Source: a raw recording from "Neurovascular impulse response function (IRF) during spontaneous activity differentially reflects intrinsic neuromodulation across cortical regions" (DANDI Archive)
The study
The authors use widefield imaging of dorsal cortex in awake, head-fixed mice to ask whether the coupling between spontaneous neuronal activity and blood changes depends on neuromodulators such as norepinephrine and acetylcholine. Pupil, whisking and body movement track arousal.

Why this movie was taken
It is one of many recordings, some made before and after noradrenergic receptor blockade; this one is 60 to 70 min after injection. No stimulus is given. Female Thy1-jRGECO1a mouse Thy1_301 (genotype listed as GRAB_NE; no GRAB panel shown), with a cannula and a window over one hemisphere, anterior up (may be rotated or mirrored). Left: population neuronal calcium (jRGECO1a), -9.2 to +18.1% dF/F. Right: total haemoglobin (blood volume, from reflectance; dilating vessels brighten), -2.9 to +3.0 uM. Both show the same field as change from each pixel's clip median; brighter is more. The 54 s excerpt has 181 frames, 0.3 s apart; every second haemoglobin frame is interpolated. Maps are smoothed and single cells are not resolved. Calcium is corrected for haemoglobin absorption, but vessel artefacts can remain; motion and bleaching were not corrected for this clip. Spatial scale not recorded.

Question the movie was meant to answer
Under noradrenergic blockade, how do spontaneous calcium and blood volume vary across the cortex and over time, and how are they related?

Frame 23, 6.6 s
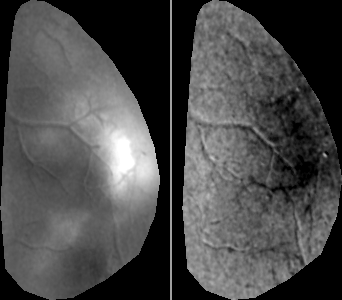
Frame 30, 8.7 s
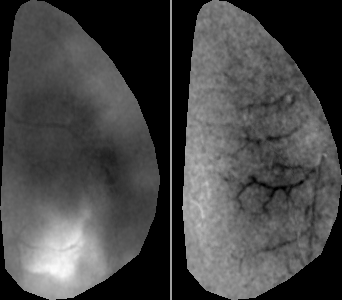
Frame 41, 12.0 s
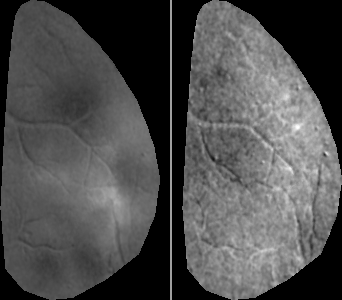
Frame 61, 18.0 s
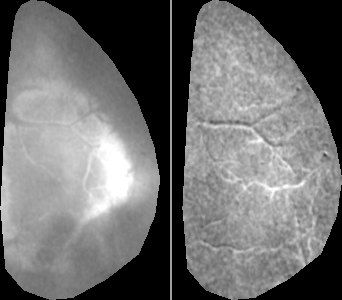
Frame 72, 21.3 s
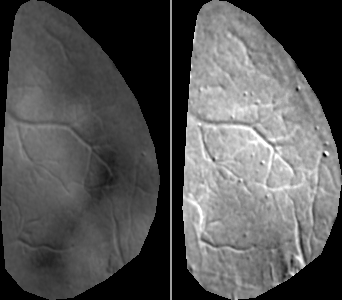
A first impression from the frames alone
Pial arteries and the tissue they cross change blood volume separately, in both directions. Seen: at 8.7-9.0 s the lateral arterial branches are sharply low while much of the tissue between them is near its median. At 43.2-44.7 s a smooth diagonal band of anterolateral-to-lateral tissue is strongly low, while arteries at its edges and medial branches are high and no dark arterial tree stands out inside it until about 46.2 s. Total haemoglobin pools arteries, capillaries and veins. A tissue deficit without a matching dark artery could be capillary or venous emptying, or upstream diversion. A dark artery over normal tissue could be surface constriction buffered downstream. Averaging both compartments may be one reason the calcium-to-blood correlation is modest.

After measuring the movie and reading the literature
Surface arteries mostly follow nearby tissue, sometimes late
Surface arteries that seem to fill and empty separately from the brain tissue around them mostly rise and fall with it, but at the two moments singled out they ran one to two seconds behind, so a snapshot catches one dark and the other not yet.

What cannot be tested here comes first. The clip has no oxygenation maps, diameters or flow, so capillary, venous and arterial shares cannot be separated, and vessel identity is inferred. The only baseline movie has weak slow signals and much movement; coupling appears at just 2 of 17 sites there.

The reader saw dark lateral arteries over near-normal tissue, then a dark band without dark arteries, and proposed separate changes. I regressed out an embossed motion relief that makes up 49% of fine haemoglobin variance, segmented vessels by slow fluctuation, and compared each stretch with tissue 5-15 pixels away. I rely on vessel minus tissue, because vessel pixels contain tissue light.

Most of the clip argues against separate compartments. Vessel excess follows local tissue with r of at least 0.5 at 20 of 23 sites, and 22 of 23 beat time-shifted controls. The same line shapes moved into tissue show none of this. Four of five other movies agree.

The named moments are real departures, though as delays. At 8.4-9.0 s tissue beside the vessels was already recovering (-0.9 uM, not near its median) while vessel excess stayed near its lowest. At 43.2 s tissue around the vessels in the band had fallen to -1.06 uM while their excess was only -0.07 uM, against a predicted -0.60 uM; the excess bottomed at 45.6-46.2 s. Both are 1.2-1.8 s delays. The delay is not fixed: in the 12-22 s rise vessels were, if anything, early (-0.51 s), and across sites 12 of 23 were within 0.6 s, 8 late and 3 early. A small tissue-first median is significant here and in two of five other movies, and absent in the same mouse earlier after injection.

Median subtraction sets each pixel's zero, so 'near median' in a frame does not mean resting volume; contrast scaling and snapshots at turning points exaggerate the separation. Interpolation makes alternate frames dependent, and the 54 s excerpt holds only a few cycles. These could produce the impression of independence, but I do not expect them to produce a 1-2 s delay, because both compartments were processed alike (inference).

The band follows its own calcium fall by about 2.6 s, consistent with ordinary coupling. Pooling did not lower the calcium-blood correlation. The nearest opened paper shows evoked retrograde spread to pial arteries, and variable onset along arbors is known. What is left as new is small: delayed vessels in two spontaneous troughs of one clip, mechanism untested. The source paper itself could not be found.

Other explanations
1. Largely independent compartments (buffered constriction, capillary/venous emptying): against, excess r>=0.5 at 20 of 23 sites; for, excess departs from its tissue prediction by 0.3-0.5 uM for about 1-2 s at both named events. As more than a delay: about 0.10.
2. Motion/emboss artefact: PC0 is 49% of fine Hb variance, but slow vessel components are one-signed, and artery-tissue r and lag are unchanged without its removal. The event delays were not re-run without regression. About 0.04.
3. Tissue light mixed into vessel pixels: it inflates raw r (0.96), so raw r is not the main evidence; displaced line shapes give excess r -0.17. About 0.05.
4. Upstream vessels follow medial territory: not seen here (median dx -2.4 px, p=0.56), 4 px medial in rec_16137812 (p=0.003). About 0.03.
5. Pooling lowers the calcium-blood correlation: peak r 0.50 tissue, 0.47 artery, 0.50 pooled. Not supported in this clip.

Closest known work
Nearest: PMC7481125 (opened in passages): in awake mice, a stimulus-evoked total-Hb rise spreads retrogradely from arteriole to pial artery at about 1.6 mm/s. Same: surface artery later. Differs: evoked, not spontaneous, no blockade. Left as new: only a 1-2 s vessel delay in two spontaneous troughs of one clip.
PMC8270975 (opened in passages): onset times along cortical arbors overlap and vary between networks. Same: variable lag. Differs: evoked two-photon diameters.
PMC12715225 (opened in passages): travelling 0.1 Hz arterial waves in anaesthetised rats, proximal leading distal by 0.95 s, largely independent of neural activity. Same: spontaneous travelling HbT. Differs: species, anaesthesia, arteries only.
PMC11931294 (opened in passages): HbT by artery, vein and parenchyma during locomotion in awake mice. Same: compartment regions. Differs: locomotion, draining vein.
PMC11177117 (opened in passages): similar 525/625 nm system; its use here is inferred.

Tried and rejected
Motion regression versus none (raw r and lag unchanged); medial shift of best-matching tissue (none here); a +/-3 s tissue-to-artery filter (CV R2 0.64, no better than zero-lag r2 0.66), so a single fixed delay does not explain the residual; pooling (no difference); baseline as control (undecided). My first draft quoted raw artery values as 'excess' and called the lag fixed; a check corrected both.

